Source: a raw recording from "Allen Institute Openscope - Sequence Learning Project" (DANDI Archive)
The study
Head-fixed mice passively watch three 2 s natural movie clips (A, B, C) while two-photon microscopy images four visual cortical areas at two depths each. Random-order sessions come before and after training on the fixed sequence A-B-C. The project asks whether cortical neurons come to predict a learned sequence, and whether this is common to several areas.

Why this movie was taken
It is one of many recordings, not chosen for its content, and may be uneventful. Awake male mouse 684475 (109 days, Cux2-CreERT2;Camk2a-tTA;Ai93), 3 earlier training sessions on record, 2 min into a random-order session. Area PM, 270 µm deep. GCaMP6f in upper-layer excitatory neurons brightens when a cell fires. Left: fluorescence, fixed contrast. Right: same field as dF/F against each pixel's median in this clip, 0% black to +42% white; flickering speckle is noise. 142 frames over 59.25 s, about 0.42 s apart, each averaging 4 raw frames; smoothed; motion-corrected by the authors; 1.19 µm per pixel. Brief events are blurred. Recorded running speed is 0 throughout. Onsets (s): A 2.8, 6.8, 20.8, 22.8, 24.8, 30.8, 44.8, 50.8, 52.8, 58.8; B 8.8, 12.8, 18.8, 32.8, 36.8, 48.8; C -1.2, 4.8, 10.8, 16.8, 28.8, 34.8, 42.8, 46.8, 54.8, 56.8; grey 0.8, 14.8, 26.8, 38.8, 40.8.

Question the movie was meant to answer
Which cells, if any, change brightness, when, and is there any consistent relation to particular clips or grey screen?

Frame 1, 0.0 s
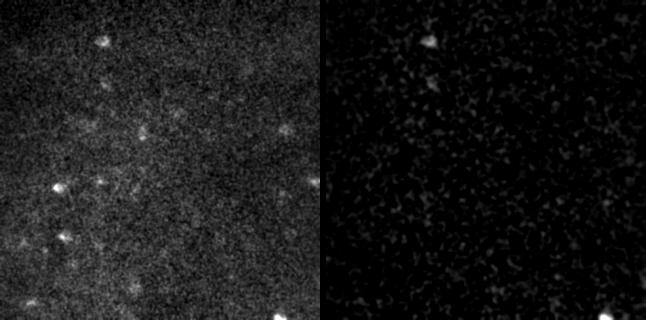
Excitatory neurons of the upper layers in area PM, a higher visual area that receives input from V1 among other sources, are being filmed 270 µm down in an awake, stationary mouse. Spikes open voltage-gated calcium channels, and GCaMP6f binds the entering calcium and brightens; the signal rises quickly and fades over several hundred milliseconds or more, so each 0.42 s frame shows recent firing, not single spikes. The randomly ordered clips and grey screens test whether particular cells follow particular images. With the order shuffled, a response that repeats with one clip would point to its visual content, while isolated events could equally reflect arousal or ongoing cortical activity.

Clip C has been on for 1.2 s, and the population is mostly quiet. Calcium is clearly above the clip median in one cell cut by the lower edge, which saturates the dF/F scale, and more modestly in a cell near the upper edge, with a possible faint rise in a neighbour just below it. Two bright cells near the left margin show no matching dF/F, so they are at their usual level, perhaps from high indicator expression or steady calcium. Whether clip C drove the active cells cannot be judged from one frame.

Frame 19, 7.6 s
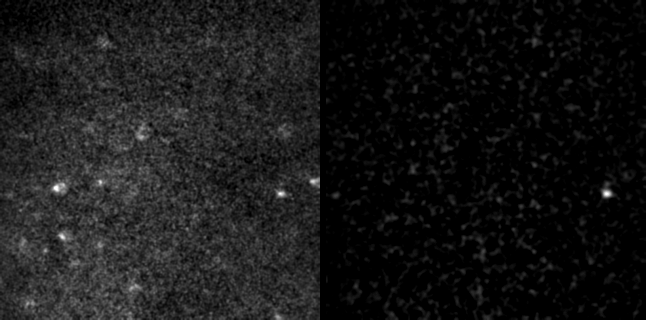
Small, different sets of neurons fire in turn, and clip C's return brings back the cells active in it before. After the first C, the lower-edge cell stays strongly raised into grey and is near its median by 1.7 s, as expected when firing stops and calcium is cleared; the upper cell is near its median by 1.3 s. During grey, a lower-left cell peaks at 1.7 s and is still raised at 2.5 s, so firing here does not require a movie clip.

In the second C, the upper cell rises 0.7 s in (5.5 s), together with a smaller neighbour about 17 µm below it that is stronger and still raised at 5.9 s. The lower-edge cell brightens 1.1 s into C, close to the 1.2 s at which it was active before. Two trials only suggest a response to C.

A cell near the right margin is raised from late C through grey, then fires in short bursts 0.6 s into A, around the start and end of C, and most strongly 0.8 s into the next A (7.6 s), so its activity is not tied to one clip.

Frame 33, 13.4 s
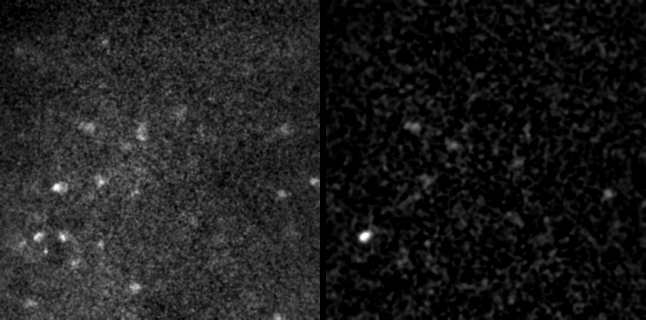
Firing keeps passing between sparse, mostly different neurons, with most calcium signals lasting a second or two. The right-margin cell is at baseline late in clip A (8.4 s), then rises with an upper-right cell in the very frame in which B begins (8.8 s). Both peak 0.4 s into B and are back near baseline by 10.5 s. Their onset is so close to the switch that ongoing firing is as likely as a response to B.

A second upper-left cell, about 50 µm below the pair active in C, peaks late in B (10.1 s) and is active again mid-C (11.8 s). A cell left of centre, faintly raised in B, peaks 0.5 s into C (11.3 s), and the lower-edge cell brightens 1.0 s into C (11.8 s), its third C in a row, while the upper-left pair stays almost silent.

Clip B's return gives a first comparison: a left-side cell fires at 0.2 s and a lower-left cell strongly at 0.6 s (13.4 s), while the right-margin cell is only weakly raised and the upper-right cell silent. That gives no clear repeat yet, though B's later part has not been seen.

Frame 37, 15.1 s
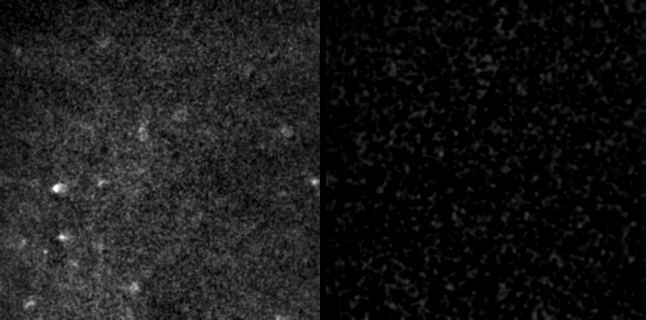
The population falls quiet as clip B runs out. The lower-left cell that fired strongly 0.6 s into B has much less calcium by 13.9 s and is near its median at 14.3 s, consistent with a short burst followed by calcium clearance and GCaMP6f unbinding. A cell left of centre, faintly raised at 13.4 s, peaks modestly at 13.9 s and is also flat by 14.3 s, when the left-side cell active early in B flickers weakly.

The upper-right cell that fired at the start of the first B rises weakly 1.1 s into this one. The two responses fall in B but at different moments, and the second is much weaker, so they are only suggestive.

At 0.3 s into grey (15.1 s) no cell clearly stands out, so B's offset has not yet evoked a visible response; a later one remains possible.

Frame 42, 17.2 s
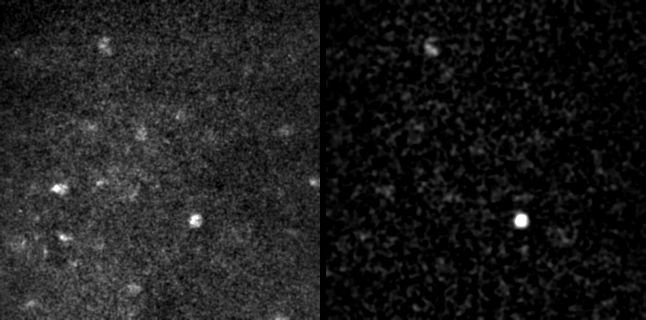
Neurons start firing again well after the switch to grey and before clip C, so most of this activity cannot be a response to C. The left-side cell fires 0.7 s into grey, dims, brightens again at 16.4 s and is near baseline by 17.2 s, suggesting two short bursts. The upper-right cell that was active in both B's fires briefly and moderately at 16.0 s, so it does not need B.

The strongest event is in a cell below and right of centre, which saturates dF/F at 16.4 s, about 0.4 s before C, and stays saturated at 17.2 s. Repeated spiking probably keeps its calcium high. With the order random, anticipation of C is unlikely; ongoing activity or a late response to grey fits better.

One bright left-margin cell, and more weakly its neighbour, rises around C's onset after a faint earlier increase, so it is not permanently static. Only the upper-left pair has timing suited to a response to C: both cells are rising 0.4 s into the clip, as they rose 0.7 s into the C at 4.8 s, although they were almost silent in the C between.

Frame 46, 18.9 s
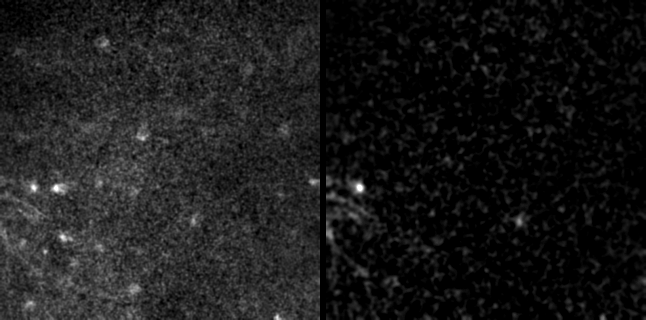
Clip C again engages the cells that were active in earlier C's. The two upper-left neighbours fire a brief, strong burst together, peaking 0.8 s into C (17.6 s), much lower 0.4 s later and nearly flat by 18.5 s. The lower-edge cell is moderately raised 0.8–1.3 s into C, its fourth C in a row at about this time. The repeats make a C-related response plausible, though the upper-left pair skipped one C. The cell below and right of centre drops steeply by 17.6 s and stays only slightly raised, as expected when sustained spiking stops and calcium is cleared. A left-side cell and the upper-right cell rise weakly mid-clip.

At 18.9 s a compact soma beside the bright left-margin cell, faintly active around C's onset, lights up abruptly, with fine curved lines running from the left margin below it. Resting cells keep their usual sharpness and position, so a lasting tissue shift is unlikely. The lines may be dendrites of one or more neurons at or beyond the margin sharing a brief calcium event, but an artefact within this frame remains possible. B began only 0.1 s earlier, so a response to B is doubtful.

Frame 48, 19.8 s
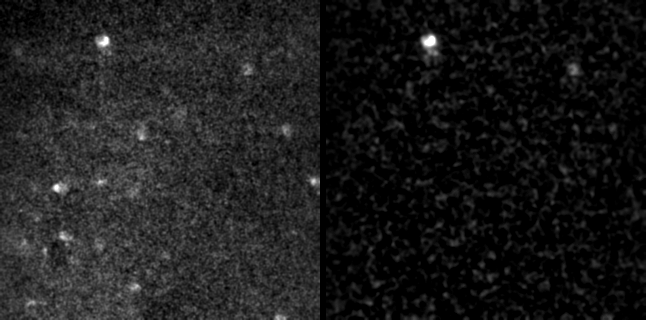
Clip B is under way, and a sparse group of neurons now carries most of the activity. The larger upper-left cell, flat at 18.5 s, begins to gain calcium 0.5 s into B and saturates dF/F by 1.0 s (19.8 s), a second burst separate from the one in C. Its small neighbour just below rises with it, more weakly. Both burst in C, so neither is C-specific, and their repeated joint firing suggests shared input. The lower-edge cell is also modestly raised early in B.

The upper-right cell rises moderately 1.0 s into B. It has now been active in all three B's, but at moments from 0 to 1.1 s and also in grey and C, so a response to B remains only a hint. The right-margin cell, active in the first B, shows no clear rise.

The compact left-margin signal and the lines below it almost vanish within 0.4 s. Several other brief signals in this field fall as steeply, so the speed alone does not mark them as an artefact.

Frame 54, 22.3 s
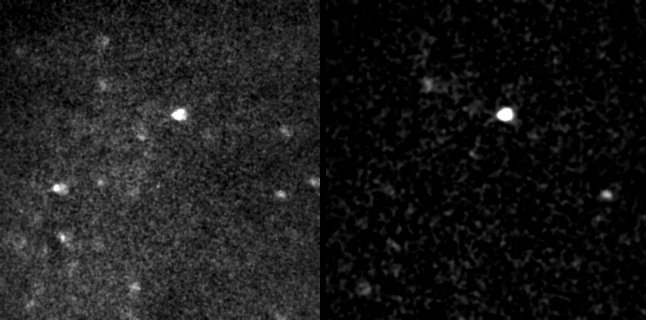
Activity passes to new neurons as clip B ends and clip A begins, and one central cell builds up to a strong discharge. Its calcium is faintly and diffusely raised 0.6 s into A and clearer at 1.1 s, and it saturates dF/F as a compact soma at 1.5 s (22.3 s). This suggests firing that intensified over about a second; the early diffuse signal may come partly from surrounding neuropil. No comparable rise was noted in the earlier A samples, but A repeats at 22.8 s, which offers a direct test.

A lower cell is already active 0.2 s before A, peaks just after its onset and is flat by 21.4 s, so A cannot have started that burst. The upper-left cell's strong B activity collapses by 20.2 s; it rises briefly again 1.1 s into A, again arguing against clip specificity. A cell below it, raised at 20.2 and 22.3 s, is probably a separate neuron.

A cell near the right margin also fires at 22.3 s. If it is the earlier right-margin cell, its timing differs from the previous A, when it was quiet by 1.6 s.

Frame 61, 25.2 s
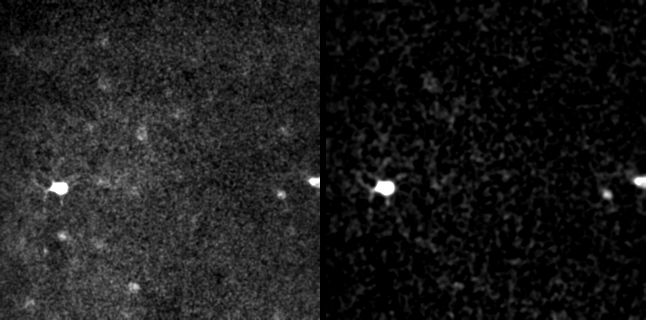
Clip A, shown three times in a row, does not bring back the central cell's discharge: its calcium falls from 22.3 s to near baseline by 23.5 s, and the cell is silent 1.6 s into the second A, close to the moment of its earlier peak. The burst was therefore probably ongoing activity rather than a reliable response to A.

The cell below the upper-left one fires briefly at the end of the first A, as a ring consistent with GCaMP6f kept out of the nucleus. The right-margin cell peaks at 23.1 s and stays raised through 25.2 s, across all three A's; such a long signal implies repeated firing, not slow clearance of one burst.

At 25.2 s, 0.4 s into the third A, the bright left-margin cell abruptly saturates, with short processes that look like proximal dendrites, so its high resting signal did not mean it was inactive. A separate cell at the right edge fires with it. Neither rose 0.3 or 0.7 s into the second A, so shared onset drive is unproven.

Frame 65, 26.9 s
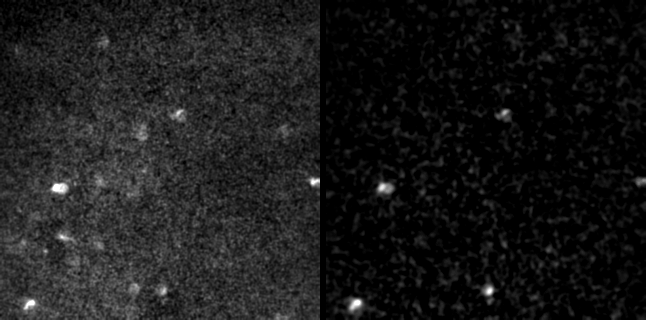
The left-margin neuron's large calcium event winds down, and its partner at the right edge fades alongside it. The left-margin soma stays saturated through 26.1 s, shrinks by 26.5 s and is only modestly raised at 26.9 s. Its decline over about a second fits strong spiking that ended before calcium and GCaMP6f recovered, though saturation hides the true peak. Its processes fade before the soma, probably because thin dendrites clear calcium faster or because their weaker signal sinks into noise sooner. The right-margin cell is nearly flat by 25.6 s, ending its long activity.

The upper-right cell seen in every B so far rises modestly 1.3 s into A, which weakens its apparent B preference. A lower-left cell fires 0.3 s before grey and stays active, so grey did not start that burst. The central cell that discharged late in the first of the three A's brightens again 0.1 s into grey, with a lower cell, so their firing probably began at the end of A. It was silent at the end of the second A, so this is at best an inconsistent repeat.

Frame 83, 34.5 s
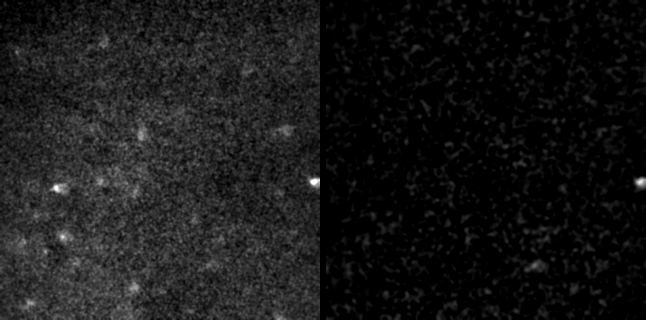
A neuron at the right edge enters an active state that outlasts individual clips. Its calcium is weakly raised from 28.2 s in grey, strong 0.6 s into C and saturating late in C (30.7 s). It falls by about half 0.7 s into A (31.5 s), then climbs again 1.1 s into A and stays saturated through 34.0 s, well into B, before dropping by 34.5 s. GCaMP6f should fade sooner after one burst, so at least two bouts of repeated spiking are needed, and no single clip explains them. The bright left-margin neuron stays near baseline, so their earlier coactivity was not a fixed pairing.

Clip C's familiar cells return: both upper-left neighbours rise 0.6 s in (29.4 s), and the lower-edge cell is weakly raised 1.0–1.5 s in, its fifth C in a row. The central cell rises too. A cell left of centre peaks only 0.2 s into C, having begun in grey, so C did not start it.

The right-margin cell fires before A begins and peaks 0.7 s into it. A cell near the centre is active 1.1 s into A. The upper-right cell barely rises 1.2 s into B, its weakest B response.

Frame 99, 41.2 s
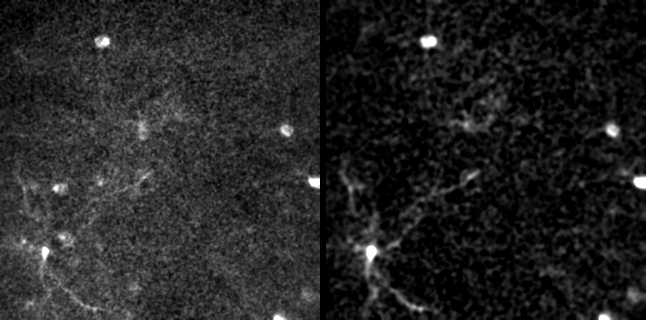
The population passes from sparse firing through near silence to an abrupt co-brightening that looks like a shared calcium event. In C, two neighbouring cells below and right of centre are active, one from before the clip, the right-edge cell's long activity ends, and the lower-edge cell rises again 1.3–1.8 s in and stays high into B. The upper-left pair is silent in this C, and the upper-right cell is silent throughout this B. The central cell then fires late in B (38.2 s) and stays raised into grey.

The lower-left soma and lower-edge cell are already active by 40.8 s, at the grey-to-grey boundary. At 41.2 s upper-left, right-edge and lower-edge somata, and an upper right-margin cell distinct from the earlier one, brighten too, while the lower-left neuron lights up with its long dendrites. Background fluorescence across the field reaches its highest level of the recording so far. One grey followed another, so no image change explains this. Widespread spiking, with action potentials invading dendrites, would fit ongoing activity or arousal. The field did not move sideways and resting cells are only slightly dimmer, so a depth shift is less likely, though not excluded.

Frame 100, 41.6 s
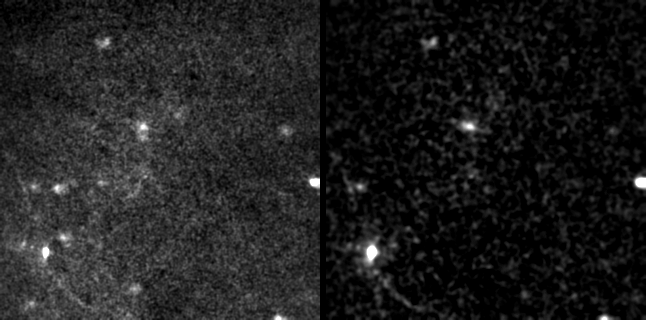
The co-brightening breaks up cell by cell within 0.4 s, still during the second grey, so no clip drives the change. The larger upper-left cell drops from saturation to a weak rise, and the upper right-margin cell is nearly flat. The lower-left soma and right-edge cell stay saturated, suggesting more spiking or a larger calcium load. The lower-left neuron's long dendrites mostly disappear, leaving only a fainter lower branch that has lost about half its signal. Thin dendrites have a high surface-to-volume ratio and usually clear calcium faster than the soma, so this order fits action potentials that invaded the dendrites.

Meanwhile, a cell left of centre sharpens from a diffuse, branching signal into a bright, compact soma, and a left-margin cell rises modestly, probably new firing. Resting cells do not sharpen at the same time, as they should if the tissue were settling back into focus. The uneven decay favours real calcium activity in at least some cells, without excluding a small depth shift.

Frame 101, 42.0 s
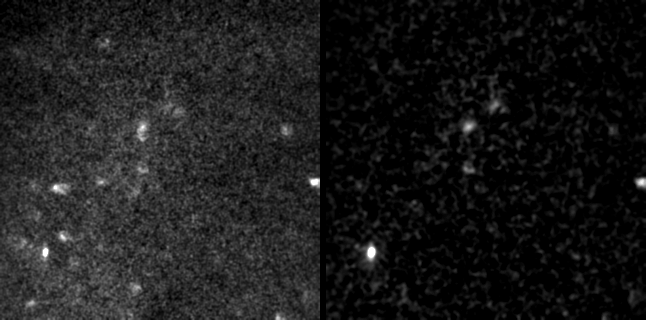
The co-brightening is mostly over by 1.2 s into the second grey, leaving a few neurons with high calcium. The lower-left soma still saturates dF/F, but its footprint is smaller and its surrounding halo is gone, with its last dendritic branch barely above baseline. This extends the dendrites-before-soma order and fits a large somatic calcium load being cleared, or some continued spiking. The right-edge cell is fading too, while the upper-left, lower-edge and left-margin signals are nearly flat, so the left-margin rise was brief.

The left-of-centre cell has dropped from its sharp peak to a moderate signal. A cell just above and to its right rises weakly, as does a ring-like one below it, consistent with GCaMP6f outside the nucleus. Clip C is still 0.8 s away, so neither rise can be a response to it; both are probably ongoing activity. The usually bright left-margin soma is at its ordinary level throughout the event, so the quieting needs no return of the tissue to its normal depth.

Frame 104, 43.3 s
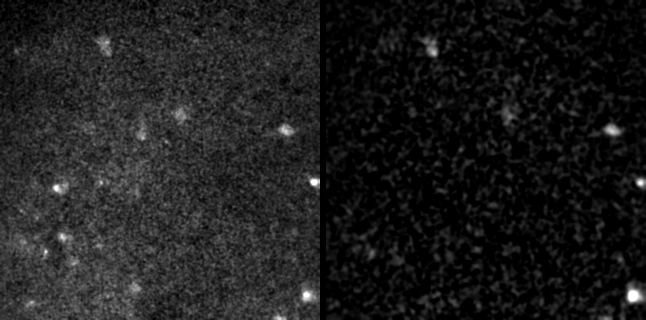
A neuron in the lower-right corner, modestly raised in the 41.2 s event, fires strongly at 42.4 s, 0.4 s before clip C, so C cannot have started it. A thin process extending from its soma lights up too, weakens at 42.9 s and is almost gone at 43.3 s while the soma stays saturated. This repeats the dendrite-before-soma order without a field-wide co-brightening, which favours real dendritic calcium entry over a depth shift here. The upper right-margin cell also begins rising in grey and strengthens into C. Meanwhile the lower-left soma falls to near baseline over about a second, as its calcium is cleared, and the left-of-centre cell fades.

The upper-left pair is flat 0.1 s into C but active at 0.5 s, the small lower cell more strongly, with a weak rise in the central cell. The pair rose 0.4–0.8 s into three earlier C's, making it a good candidate for a C-related response. The small cell was silent in the 41.2 s event, so it does not simply follow its neighbour. Yet the pair barely fired in two other C's and fired in B, so the preference is neither reliable nor exclusive.

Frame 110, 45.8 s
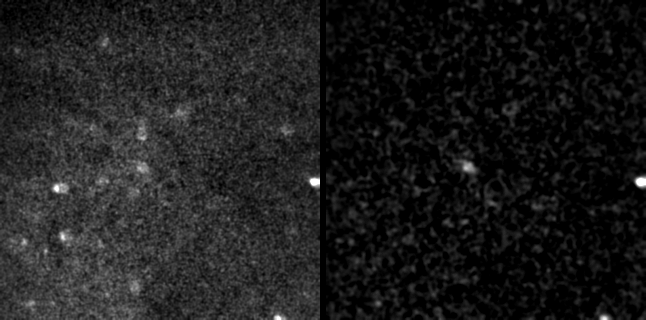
Clip C again engages its usual cells before activity passes to others in clip A. The larger upper-left cell peaks 0.9 s into C, is nearly flat 0.4 s later, then fires alone as a ring 0.2 s after A begins; its small neighbour fires only in C. The lower-edge cell saturates dF/F 0.9 s into C and stays high into A before shrinking by 45.8 s, probably through repeated spiking. It has now been active about 1–1.5 s into all seven C's, the most consistent relation so far, though the strength varies widely and it also fired strongly in grey.

The lower-right soma fades over about a second, and the upper right-margin cell faster. Two other cells on the right fire weakly 1.7 s into C. The right-edge cell, never quite quiet, jumps to saturation 0.6 s into A; it also fired early in the third A at 25.2 s, but was active in grey, B and C too. A cell near the centre joins 1.0 s into A. It was active 1.1 s into the A at 30.8 s and weakly near this time in two others, a tentative A preference, but not in every A.

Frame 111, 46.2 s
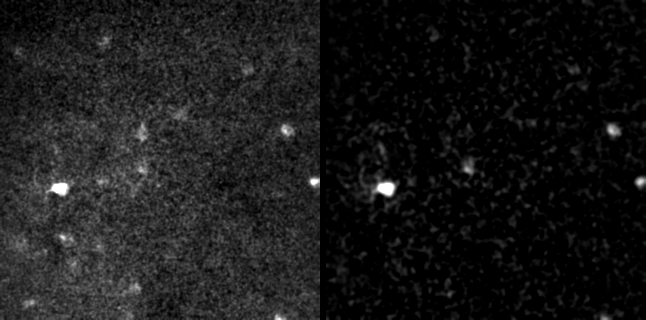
The bright left-margin neuron fires a strong burst late in clip A. Its soma goes from no visible dF/F at 45.8 s to saturation 1.4 s into A, with a short process at its base and faint curved ones above. These are probably proximal dendrites sharing the calcium event, as at 25.2 s. That earlier burst also came during A and alongside the right-edge cell, but 0.4 s after onset. The two bursts therefore do not mark the same moment in the clip. Here the right-edge cell led and is already dimming as the left-margin cell peaks, so common drive to the pair is possible but not tight.

The upper right-margin cell, last active in grey and C, fires again; the lower right-margin cell, about 77 µm away, is quiet. The upper-right cell rises only weakly, at about the moment it rose in the A at 24.8 s, a tentative repeat. The cell near the centre that joined at 1.0 s is fading, and the lower-edge cell is still falling, consistent with calcium clearance after firing.

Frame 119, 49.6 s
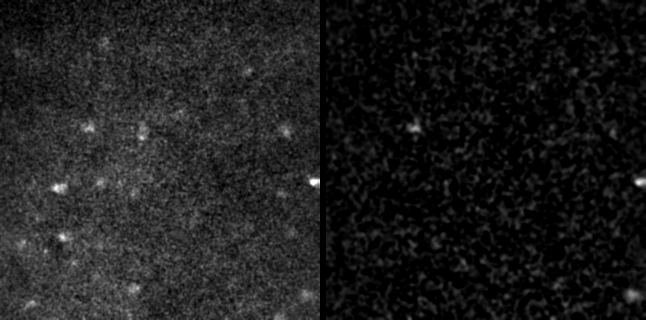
Activity hands over again as A gives way to C and then B, with no field-wide response to either switch. The left-margin soma falls from saturation to a weak signal within 0.4 s, its processes vanishing, then rises modestly 0.7 s into C and is nearly flat 0.4 s later. The rebound suggests a second, smaller burst. The upper right-margin cell saturates dF/F 1.8 s into A, so C did not start its burst; it fades through C and rises weakly again early in B.

Clip C's candidates respond again. The small upper-left cell fires strongly 0.7 s into C without its larger neighbour and is still weakly raised at 1.5 s, so it is clearly a separate neuron. Its activity 0.4–0.8 s into five C's is a consistent timing, though it skipped others. The lower-edge cell is weakly raised 0.7–1.5 s in, as in every C so far.

A lower-right cell begins late in C, is strong 0.4 s into B and is already fading at 0.8 s, when a left-side cell becomes clear. The right-edge cell brightens too. The upper-right cell is only weakly raised by 0.8 s.

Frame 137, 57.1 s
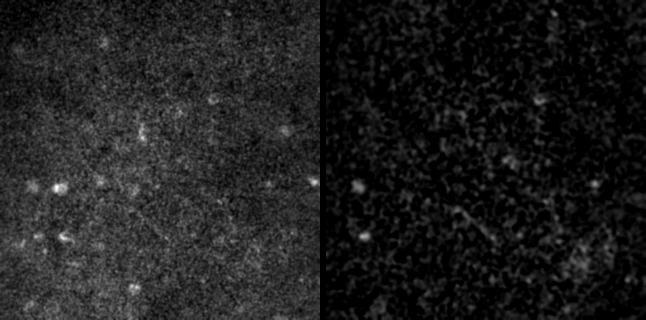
Activity keeps passing between sparse cells through B, two A's and two C's. The upper-right cell fires strongly 1.2 s into B (50.0 s) and is still raised as A begins. It has now been active in five of six B's, four of them between 0.9 and 1.2 s, but one response was weak and it also fired in grey, A and C. The central cell fires 1.3 s into the first A, is flat by 52.9 s, then fires again 1.4 s into the second, near the 1.5 s of its discharge at 22.3 s, yet it was quiet at that moment in most other A's. The right-edge cell rises 1.7 s into the first A (52.5 s) and is saturated when the second begins, so that A's onset did not start it.

The upper-left pair shows at most a weak rise in the first of the two C's and nothing early in the second, and the lower-edge cell is silent in the first. A lower-left cell instead fires strongly there and fades, while a left-margin neighbour rises before the second C.

At 57.1 s a thin, straight process and a diffuse lower-right patch brighten. With resting cells in their usual focus and position, dendritic and neuropil calcium is the likelier cause.

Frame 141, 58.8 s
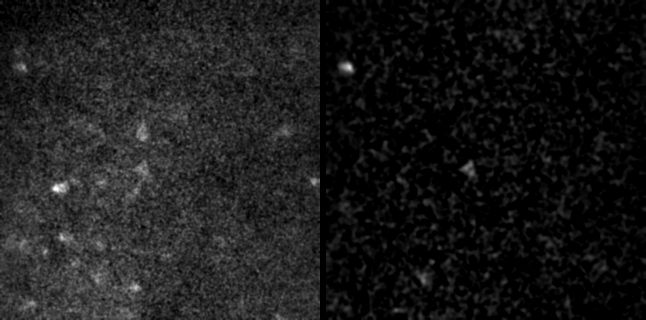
Neurons fire in succession through the last clip C, but the C candidates fail. Neither upper-left cell shows a clear rise 0.3–1.2 s into C, and the lower-edge cell stays silent throughout, its second missed C in a row after eight with activity. Their relation to C may be real but variable, or chance. Instead, a cell right of upper centre, already raised at 57.1 s, peaks at 57.6 s and then fades, while one below and right of centre, which also fired in two earlier C's, peaks at 58.0 s and is nearly flat 0.4 s later.

A cell near the centre fires at 58.4 s, its calcium then outlining a triangular, pyramidal-like soma; this is the cell active about 1 s into some A's, so it is not A-specific. A cell near the upper-left margin begins rising at 58.4 s and is strong at 58.8 s, just as A begins, too early for A to have driven it.

The thin process loses more than half its signal by 57.6 s and the diffuse patch fades over about a second, which fits neurite calcium. Over this minute sparse ongoing firing dominates, and any clip preference is at most partial.

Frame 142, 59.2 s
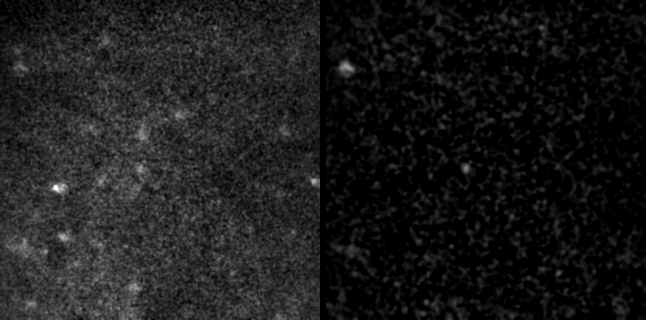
Clip A's first 0.4 s brings no clear new somatic response; the neurons already active are mainly clearing calcium. The upper-left-margin cell is lower but remains clearly raised, as expected shortly after a strong burst, with or without a few further spikes. The cell near the centre shrinks from a triangle to a small, round signal whose middle is as bright as before, and a weakly active lower cell returns to near baseline. The right-edge cell, which had sometimes fired early in A, shows no rise, further weakening its possible A preference.

The triangle's corners may have been proximal dendrites that lost calcium before the soma. However, resting cells look less like their usual selves over the last second than at any other time, so a small depth drift could also explain the change, and the earlier pyramidal-like outline is less certain. A faint, diffuse lower-left rise may be neuropil activity but barely exceeds noise. The clip ends too soon to exclude a later response to A.

